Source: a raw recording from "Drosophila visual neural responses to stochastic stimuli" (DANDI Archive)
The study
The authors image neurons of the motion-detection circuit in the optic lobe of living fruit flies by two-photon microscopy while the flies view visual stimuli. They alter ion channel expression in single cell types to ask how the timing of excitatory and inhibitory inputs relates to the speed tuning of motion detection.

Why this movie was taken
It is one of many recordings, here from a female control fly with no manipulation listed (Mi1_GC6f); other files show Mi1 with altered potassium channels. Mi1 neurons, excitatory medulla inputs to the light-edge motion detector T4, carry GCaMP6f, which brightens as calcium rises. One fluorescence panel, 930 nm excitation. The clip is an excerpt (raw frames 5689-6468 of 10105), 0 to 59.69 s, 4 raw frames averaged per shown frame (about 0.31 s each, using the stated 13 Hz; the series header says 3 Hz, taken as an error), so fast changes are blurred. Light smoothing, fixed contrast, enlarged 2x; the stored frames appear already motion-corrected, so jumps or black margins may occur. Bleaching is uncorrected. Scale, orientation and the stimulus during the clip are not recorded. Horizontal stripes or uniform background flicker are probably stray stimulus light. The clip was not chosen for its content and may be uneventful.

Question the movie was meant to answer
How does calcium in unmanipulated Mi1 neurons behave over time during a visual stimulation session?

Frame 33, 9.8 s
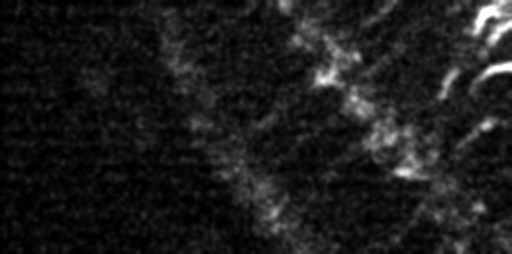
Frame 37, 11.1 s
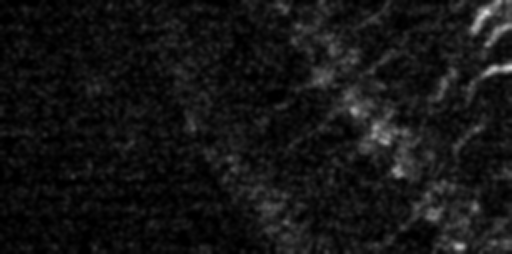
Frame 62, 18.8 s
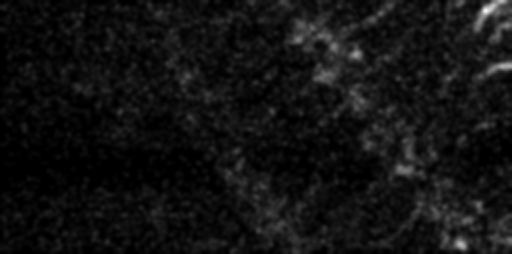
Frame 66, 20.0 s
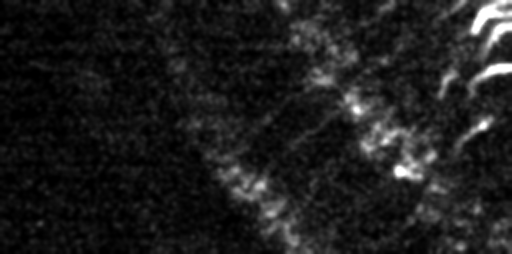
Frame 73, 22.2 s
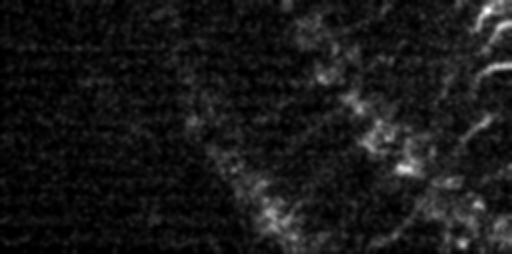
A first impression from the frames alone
Size of the stripe-onset response seems to depend on how bright the light was just before. Seen: strong shared GCaMP6f rises at 9.8, 20.0, 29.8 and 49.8 s each follow a low or falling phase. The 39.7 s stripe onset follows the brightest stray-light frame (39.4 s) and brings no rise. The 59.7 s onset follows a flash at 59.1 s and brings only a weak one, although the clip ends there. Known: Mi1 is an ON cell. Inference: the striped blocks may have an intermediate mean, so Mi1 sees an ON step after a dark frame and an OFF step after a bright one. That would explain the 'missing' response without special suppression. Slower adaptation or C2 feedback are alternatives. Only six onsets are available, and stray light is only a probable proxy for the stimulus.

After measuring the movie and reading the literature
Light cells answer steady screen, except after flash
In one recording, fly light-detecting neurons brightened at four of five switches from flickering to steady light and dimmed at the one that followed a bright flash, mostly as expected of cells that report increases of light, but only one of the three other movies that could be tested showed anything similar.

Mi1 neurons report increases of light. The first reader saw their calcium jump at most returns of a fine stripe pattern, but not at the one following a bright flash, and proposed an ordinary luminance step.

The main limits come first. There is no stimulus log and the source paper could not be opened. Only five onsets are complete. Of the three other movies that could be tested, other2 shows a weak, non-significant version (r = -0.68, p = 0.10), other3 the opposite sign with no rise (r = +0.63), and other6 no consistent relation.

Stripe blocks last about 5 s every 10 s, and their stray light is nearly constant. A steady, probably grey screen is the best reading, but is inferred. In the main movie calcium rose at four of five onsets, by 0.64 to 1.27 of its median, and fell at 39.7 s at all ten measured positions. The response follows light in the preceding second (r = -0.99, exact p = 0.017). It survives four background regions and sixteen window choices (-0.78 to -0.99), and no other phase of the cycle reaches -0.9 beyond one frame of the onset.

A luminance step fits the ordering. In flicker, Mi1 follows light of the same and previous frame, without measurable slower history. It does not clearly explain the size: three of four rises follow near-average light, two responses take 1.8 and 2.5 s to halve, and a flicker-fitted filter predicts steady blocks poorly (r 0.28). Yet parts of the frame were dim just before two of those three rises, so brief dimming could contribute. Release from contrast adaptation and local screen content remain untested. In other3, dim light before an onset gave no rise, so a dark-to-grey step is not sufficient everywhere.

Could handling of the data produce this? Averaging four raw frames hides events under 0.3 s and makes the last light value uncertain, so a brief dark or bright moment could be missed; it cannot create the one- to two-second rises. Rows scanned at different times make light values depend on the region used. The excerpt limits the count to five. Two-dimensional imaging could add focus changes, but measured displacement is small; axial movement was not measured.

Nearest known work, PMC13211874, already shows Mi1's transient ON response with a plateau and its enlargement when C2 is silenced. PMC8967382 cites rapid contrast adaptation in Mi1. What remains new is small: an onset response ordered by prior brightness in one movie, not general across flies.

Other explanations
1. Recovery from contrast adaptation or suppression built up in flicker. For: rises without a clear light step, slow decay. Against: no rise in other3 or other6; no slow history term in flicker in main, other2 or other3. 0.3 as an added factor; not tested directly.
2. Local screen content: stray light averages the screen and imaged columns may have seen something else. For: bins and flies differ. Against: global light predicts F in flicker. 0.35 as an added factor; untestable without the log.
3. Behavioural state. Against: F of main and other2 agree at r 0.64 at -1.2 s lag with at least two matching light blocks. That match is incomplete: three of five blocks fit poorly. 0.1.
4. C2 feedback after the flash: not separable, not needed. 0.05.
5. Chance with n = 5 and windows chosen after seeing the data. For: other2 p 0.10, other3 opposite sign. Against: 16 windows, 4 regions and the phase scan. 0.15.
6. Motion or stray-light leak. Against: checks. 0.02.

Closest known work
Nearest, PMC13211874 (opened passages): Mi1 GCaMP6f responds to full-field light onset with a transient that falls to a plateau and returns to baseline at offset; fast ON and slow OFF receptive field; C2 silencing enlarges the ON peak, which then decays slowly. Same: cell type, indicator, ON polarity. Left over here: onset of a steady screen after flicker, ordered by prior brightness in 5 onsets of one movie.
PMC8967382 (opened passages): L1 and L3 inputs to the ON pathway; says Mi1 shows almost instantaneous, strong contrast adaptation (citing Matulis et al. 2020, not opened). Bears on rival 1; no grey onset in the passages read.
PMC11450186 (opened passages): luminance gain control in Tm1 and Tm9, with mean-luminance intervals. Other cell types and question.

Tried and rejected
Pooling main and other2 (r -0.90, permutation p 0.002) is not used: part of their light sequence matches, so the ten onsets are not independent. Light windows of 0.3 to 4.9 s could not be told apart with five correlated onsets, so step versus adaptation stays open. Regression in flicker found no slow history. Other5 background follows F too closely (r 0.87 at zero lag) to be a light proxy. A fully shared stimulus sequence across movies is not shown.

